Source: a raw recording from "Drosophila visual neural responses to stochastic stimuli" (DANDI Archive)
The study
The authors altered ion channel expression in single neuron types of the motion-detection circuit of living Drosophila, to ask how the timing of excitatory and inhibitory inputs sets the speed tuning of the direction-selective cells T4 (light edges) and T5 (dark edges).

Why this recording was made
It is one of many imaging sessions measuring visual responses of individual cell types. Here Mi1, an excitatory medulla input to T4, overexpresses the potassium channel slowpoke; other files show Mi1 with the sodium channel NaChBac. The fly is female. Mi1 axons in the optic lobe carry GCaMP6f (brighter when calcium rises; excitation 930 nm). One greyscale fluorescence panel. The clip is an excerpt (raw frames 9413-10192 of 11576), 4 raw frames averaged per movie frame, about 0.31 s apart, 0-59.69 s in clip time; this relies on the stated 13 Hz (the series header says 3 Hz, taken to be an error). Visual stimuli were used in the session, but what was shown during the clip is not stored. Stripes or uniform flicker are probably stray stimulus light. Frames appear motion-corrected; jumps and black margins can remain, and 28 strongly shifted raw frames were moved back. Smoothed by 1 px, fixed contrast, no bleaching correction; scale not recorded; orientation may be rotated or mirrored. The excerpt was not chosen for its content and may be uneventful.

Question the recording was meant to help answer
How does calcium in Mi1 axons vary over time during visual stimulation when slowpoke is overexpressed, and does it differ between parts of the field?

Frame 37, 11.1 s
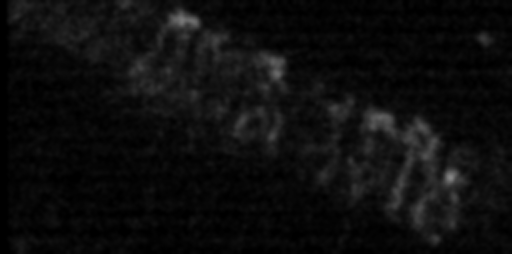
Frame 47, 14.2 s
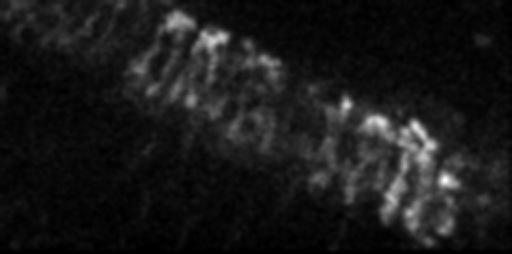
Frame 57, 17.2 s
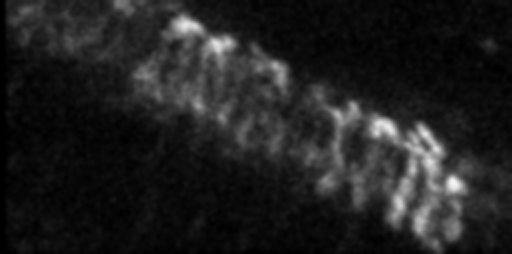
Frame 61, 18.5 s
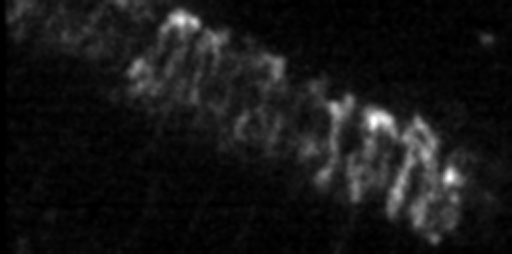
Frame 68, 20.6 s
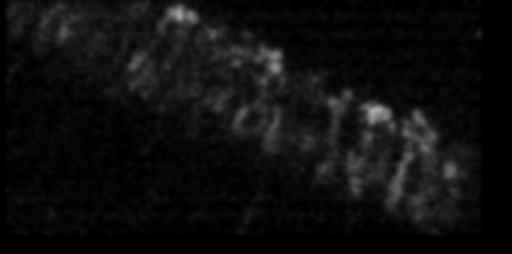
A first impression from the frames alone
The end of each high phase repeats as a dip, a crest and a fall on a tight ~10 s grid. The notes treat the short events as separate, but placed side by side they recur. Dips come near 7.4, 17.5, 27.4, 47.4 and 57.2 s, with the arched arbor low at 37.2 s. Crests come at 8.0, 18.2, 28.0, 38.2, 48.0 and 57.8 s, and falls begin within about 0.3-0.9 s of them. The crests are spaced within about one sample of 10 s. Inference: Mi1 is following a repeated stimulus segment with sub-second structure, not just a slow light/dark alternation. If so, the high phase contains a stereotyped late re-excitation, and trial averaging would be possible without stimulus records. An internal rhythm would probably drift more than this. The times come from selectively inspected samples and rely on the 13 Hz rate. At 3 Hz the period would scale by about 13/3, but the regularity would remain.

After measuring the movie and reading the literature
Fly neuron rhythm follows a ten-second visual stimulus
Calcium in fly Mi1 neurons rises and falls every 10 seconds in step with faint background stripes that mark a display switching about every 5 seconds, while the small dip and peak at the end of each high phase is no bigger than chance wiggles and is not reproduced in other flies.

Two tests count against the finding as written. The dip-to-crest rise is not larger than rises elsewhere in the high phase in any of six flies, and the complete recordings that would settle it could not be folded. No stimulus record or wild-type movie was available, and the source paper could not be read.

What is real is the 10 s grid. Mi1 cells pass light increments to T4 motion detectors. In this slowpoke fly their calcium alternates with a best period of 10.01 s, with autocorrelation peaks at about 10, 20, 30 and 40 s. One rule recovers all six dips and crests at the times the reader gave, within one 0.31 s sample.

The clock can be seen in the movie. Dark parts of the image carry faint horizontal stripes, probably stray display light. They form a 10 s square wave in six of six flies; 28 of 30 onsets are within 0.3 s of a strict grid, and the onsets sit at the same phase from file start in all six (p 0.0004). Calcium is higher in the stripe-off half in 29 of 30 cycles. One fly, rec_15983253, is weak and its mean calcium peaks after the switch. An internal rhythm is therefore unlikely. What the screen showed, and that it caused the response, are inferences. The claim covers these six flies, three slowpoke and three NaChBac.

The 'late re-excitation' is not established. In the main movie the stripes start between dip and crest, so the crest belongs to the switch. The mean rise is 47% against 38% by chance (p 0.09-0.10, or 0.71 with free alignment). The largest shrinks from 121% to 45% after correction, and two dips coincide with displacement of about 5 px. A last peak before a steep fall must look punctual.

Whether the high phase is a frozen stimulus stays open. Its average shape is shared across six flies (r 0.42-0.60), with 28 of 31 single cycles positive. But within-fly repeatability passes p<0.05 in only two of six, the control half also shows similarity in some versions, and removing background brightness abolishes the shape (r -0.04), although that may over-correct.

Frame averaging and re-shifting could make single-frame dips, but not a cycle at one protocol phase in six differently excerpted files.

The nearest opened paper imaged Mi1 with 5 s ON / 5 s OFF flashes (PMC13211874). The result is ordinary stimulus locking; what remains is a practical note that stripes recover epoch timing.

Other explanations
1) Internal Mi1 rhythm: unlikely (<3%): same 10 s clock in background stripes of 6 of 6 flies and alignment to file start.
2) Stray light added to the arbors: unlikely for the 10 s cycle (<3%): arbors change by 40-60 units, dark background by 1-2, and stripes are strongest when arbors are dim. Against my use of the stripes: within the stripe-off half, stripe strength has a mild positive correlation with arbor brightness (0.18-0.55), i.e. some leakage; its sign is opposite to the alternation.
3) Crest precision by selection (about 60%): the last peak before a steep stimulus-locked fall must look punctual, and the rise is not above chance.
4) Movement/focus: contributes to individual dips, notably 27.4 and 37.2 s (about 40%); it does not explain the 10 s cycle (R2 0.79 after regression).
5) Whole-image gain, or scattered neuropil signal, giving the shared high-phase shape (about 40%): background carries it too (r 0.31, p 0.0013); regression on background may over-correct because background contains arbor light.
6) ON transient at the switch to a steady or brighter screen, in this fly only (about 20%).
7) Slowpoke-specific late re-excitation (<5%): absent in 2 of 2 other slowpoke flies; no wild-type movie was available.

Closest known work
Nearest: PMC13211874 (opened): GCaMP6f two-photon imaging of Mi1 with 5 s ON / 5 s OFF full-field flashes, 10 s per epoch; transient at onset, plateau, return to baseline at offset. Same: Mi1, 10 s epochs, stimulus-locked rise and fall. Differs: known stimulus, no slowpoke, no late crest in the passages read. Left as new: only that stray-light stripes recover epoch timing in these files, a method note.
PMC7069908 (opened): review; Mi1 band-pass step response, white-noise imaging. No repeated-segment trace.
PMC2628722 (opened): repeated naturalistic contrast in photoreceptors and LMCs; voltage, upstream cells.
PMC8371135 (opened): ternary noise and flashes in Tm9/T5; other cells.
PMC7485980 (opened): serotonin and L2 responses; not close.

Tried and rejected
Whole-cycle fine-structure test: edges inflate it. Raw comparison of rec_15982790 and rec_15983253 at identical raw frames: raw r -0.17; high-passed r 0.48 at a lag of 4 frames, not used because stripe phases differ by about 0.9 s (3 frames; r 0.46 there) and 13 lags were scanned. Normalised sharpness as focus measure: follows brightness (r -0.80). Per-box differences: read as means only, no test. Folding all 11576 raw frames, a wild-type control and a stimulus record: not available. A check failed on syntax.
Processing: averaging 4 raw frames sets the 0.31 s resolution and could blur or shift the dip and crest by a sample, and the re-shifted raw frames could create single-frame dips; neither averaging nor excerpting can make a 10 s cycle at the same protocol phase in six files with different start frames. Absolute seconds rest on the 13 Hz rate; at 3 Hz all times lengthen 13/3.

